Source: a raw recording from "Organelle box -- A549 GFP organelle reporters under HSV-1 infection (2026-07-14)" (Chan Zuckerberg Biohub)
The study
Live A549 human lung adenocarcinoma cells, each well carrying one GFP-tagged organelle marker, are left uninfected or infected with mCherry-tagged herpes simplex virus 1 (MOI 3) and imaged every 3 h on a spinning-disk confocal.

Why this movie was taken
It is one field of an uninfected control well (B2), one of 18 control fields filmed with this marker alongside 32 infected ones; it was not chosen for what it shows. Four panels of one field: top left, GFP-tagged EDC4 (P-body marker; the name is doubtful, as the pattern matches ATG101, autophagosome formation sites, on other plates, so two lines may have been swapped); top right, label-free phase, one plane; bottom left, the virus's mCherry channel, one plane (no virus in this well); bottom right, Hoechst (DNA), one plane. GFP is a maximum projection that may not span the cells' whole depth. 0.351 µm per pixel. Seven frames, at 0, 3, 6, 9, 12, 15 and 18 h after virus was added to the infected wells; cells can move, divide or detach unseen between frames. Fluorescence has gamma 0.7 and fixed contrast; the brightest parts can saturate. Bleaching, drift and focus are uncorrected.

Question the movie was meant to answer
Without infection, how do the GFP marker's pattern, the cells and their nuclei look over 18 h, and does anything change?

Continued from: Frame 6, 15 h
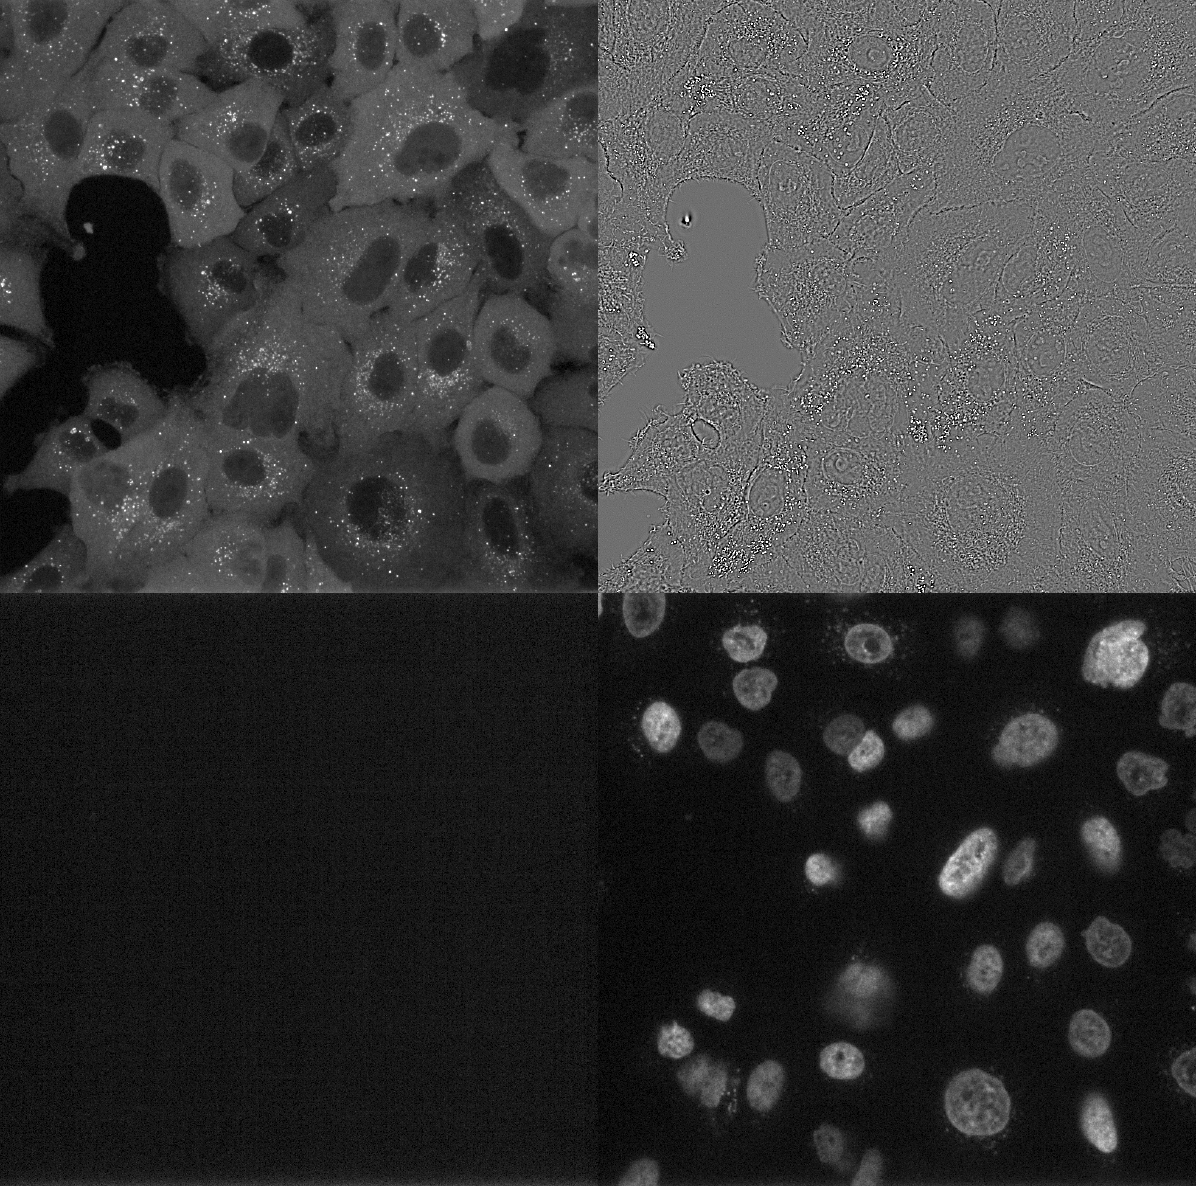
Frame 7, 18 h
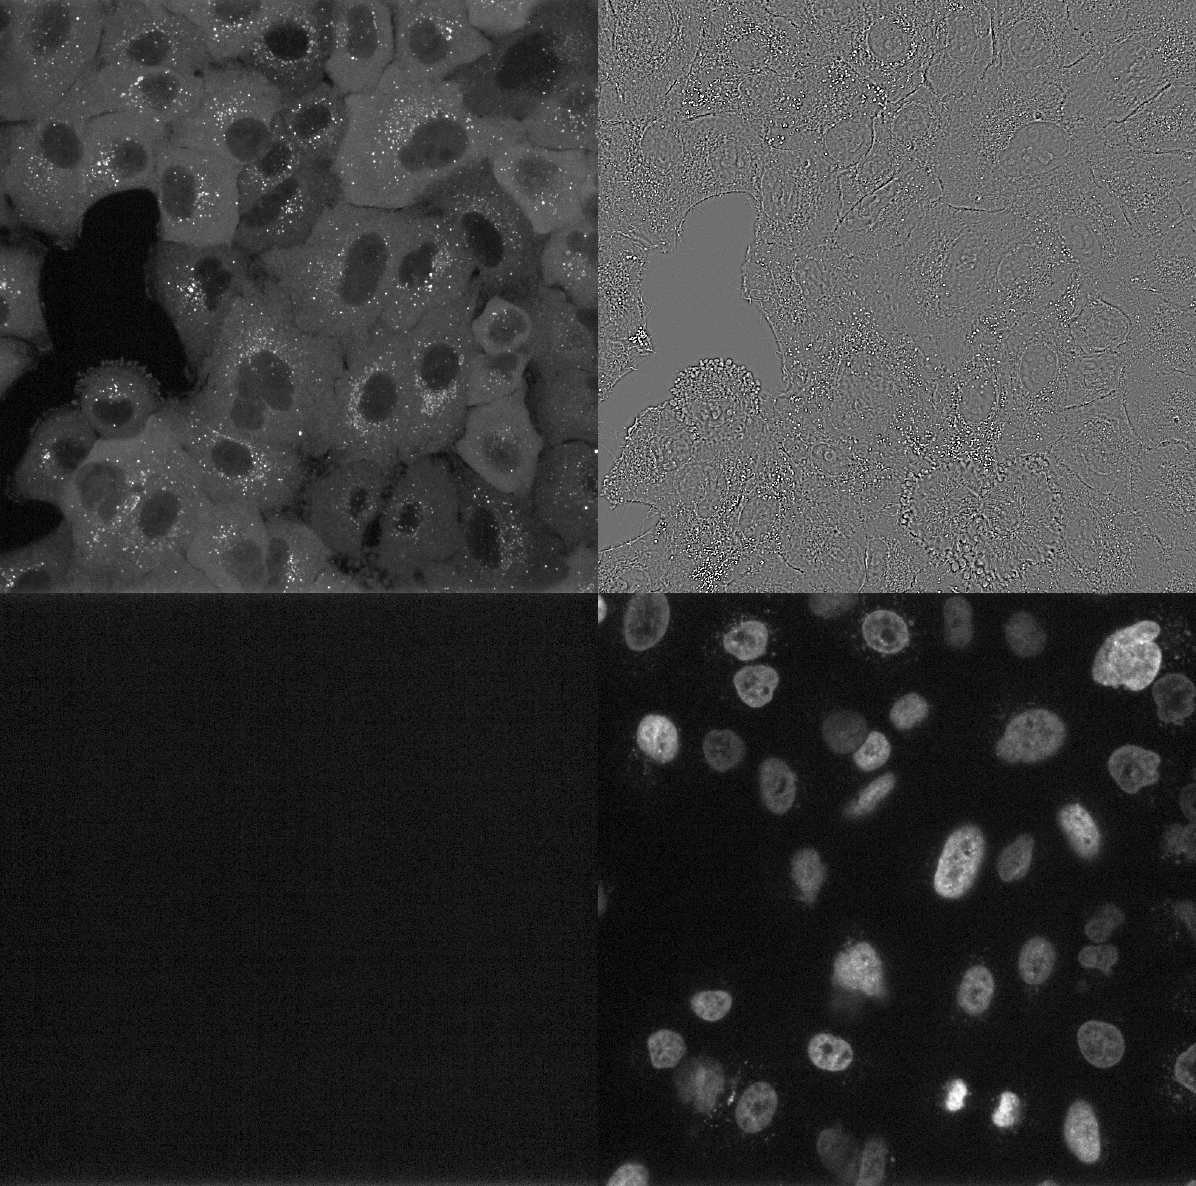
The population is still dividing at the end. In the lower part of the island, the cell with the large, round nucleus has entered mitosis and segregated its chromosomes. Two small, intensely condensed chromatin masses now sit in separating halves, and the cell margin is studded with blebs, as expected when cortical tension is high in late mitosis. The parent's bright puncta have thinned from about 27 to 6, but dozens of fainter ones remain, ringing both chromatin masses. They are therefore depleted and dimmed rather than absent, or are already re-forming, as P-bodies do late in cytokinesis (PMC3534667).

Further up the island's right side, a notched nucleus has become two small, irregular ones in adjacent cells, probably an unseen division. A faint DNA speck nearby could be a micronucleus.

The oval gap between daughters has closed, which favours exposed substrate. One of them has rounded its margin into ruffles or blebs but keeps a decondensed nucleus. Upper cells narrow the bare patch further, leaving about 7% of the field uncovered.

Over 18 h, I see division-linked puncta depletion, individual changes in nuclear shape and a small early dip in puncta density, about 37 to 33 per 1,000 µm² of cell by 3 h, with no trend afterwards; this still does not identify the marker.

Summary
These A549 cells form a proliferating, migrating epithelial sheet. Each holds a tagged protein in two linked states: a soluble cytoplasmic pool and bright puncta, either P-bodies (EDC4) or autophagosome initiation sites (ATG101). Over 18 h I saw or inferred about a dozen completed divisions, with one more underway at the end; visible nuclei rose from roughly 30 to 40, though cells also crossed the field's edges. One pair was in late mitosis at 6 h and had re-spread by 9 h; a neighbour was in mitosis at 9 h and had become two interphase cells by 12 h; a third was segregating chromosomes at 18 h. Bright puncta fell from about 11 to 1, 15 to 5 and 27 to 6 in these three while diffuse marker held level, and the first two pairs of daughters carried bright puncta by the next frame. Cells crawled over bare substrate, cutting it from about 23 to 7% of the field and joining a small group to the island by 6 h. Some nuclei stayed lobed while others smoothed, and one cell at the edge appeared with clustered small nuclei at 9 h, probably after a faulty division.

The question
Without infection, most interphase cells keep bright puncta, often near the nucleus, in a diffuse cytoplasmic background. Puncta density dips from about 37 to 33 per 1,000 µm² of cell in the first 3 h, largely as cells spread, then shows no trend; puncta per nucleus fall from about 41 to 31 as cells divide and become smaller. Three other control fields, including two from another well, lose about 23 to 34% of their density relative to local cytoplasm, much of it in the first 3 to 6 h, so an early fall needs no virus and should not be credited to infection. Its cause, settling, spreading or imaging, is not reported here. The other changes are local: bright puncta thin out in mitotic cells (6, 9, 18 h) and are back in daughters (9, 12 h), the sheet becomes denser, and individual nuclei change shape. Most nuclei are smooth ovals, but abnormal ones occur at every time, so they are not specific to infection. The mCherry channel stays empty. The movie answers this clearly for gross behaviour but only partly overall: one field cannot give the well-to-well range or the marker's identity.

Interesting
1. Bright puncta are depleted in mitosis and rebuilt within 3 h. Mitotic kinases might dissolve P-bodies or suppress autophagy initiation; both are reported (PMC3534667, PMC7138195). I am fairly confident of the depletion, but with three cells and a possibly incomplete projection, less so of its extent, and fainter puncta persisted in at least two of them. Full z-stacks every few minutes, with DDX6 or FIP200 staining, would measure it and identify the marker.

2. A pair joined by a DNA thread at 6 h separated, and one daughter nucleus was notched at 9 and 12 h. A chromatin bridge might shape the next interphase nucleus. The link is tentative: one lineage, and bridge resolution was unseen. Fast H2B and lamin imaging, comparing daughters of bridged and clean divisions, would test it.

3. Mitotic cells differ in rounding: the 6 h pair retracted strongly, leaving fibres, whereas the larger 18 h cell stayed broad with a blebbing margin. Cell size, adhesion or mitotic stage could explain this. The contrast is clear but stages may not match. Stage-matched imaging of actin and focal adhesions, with myosin inhibition, could separate these.

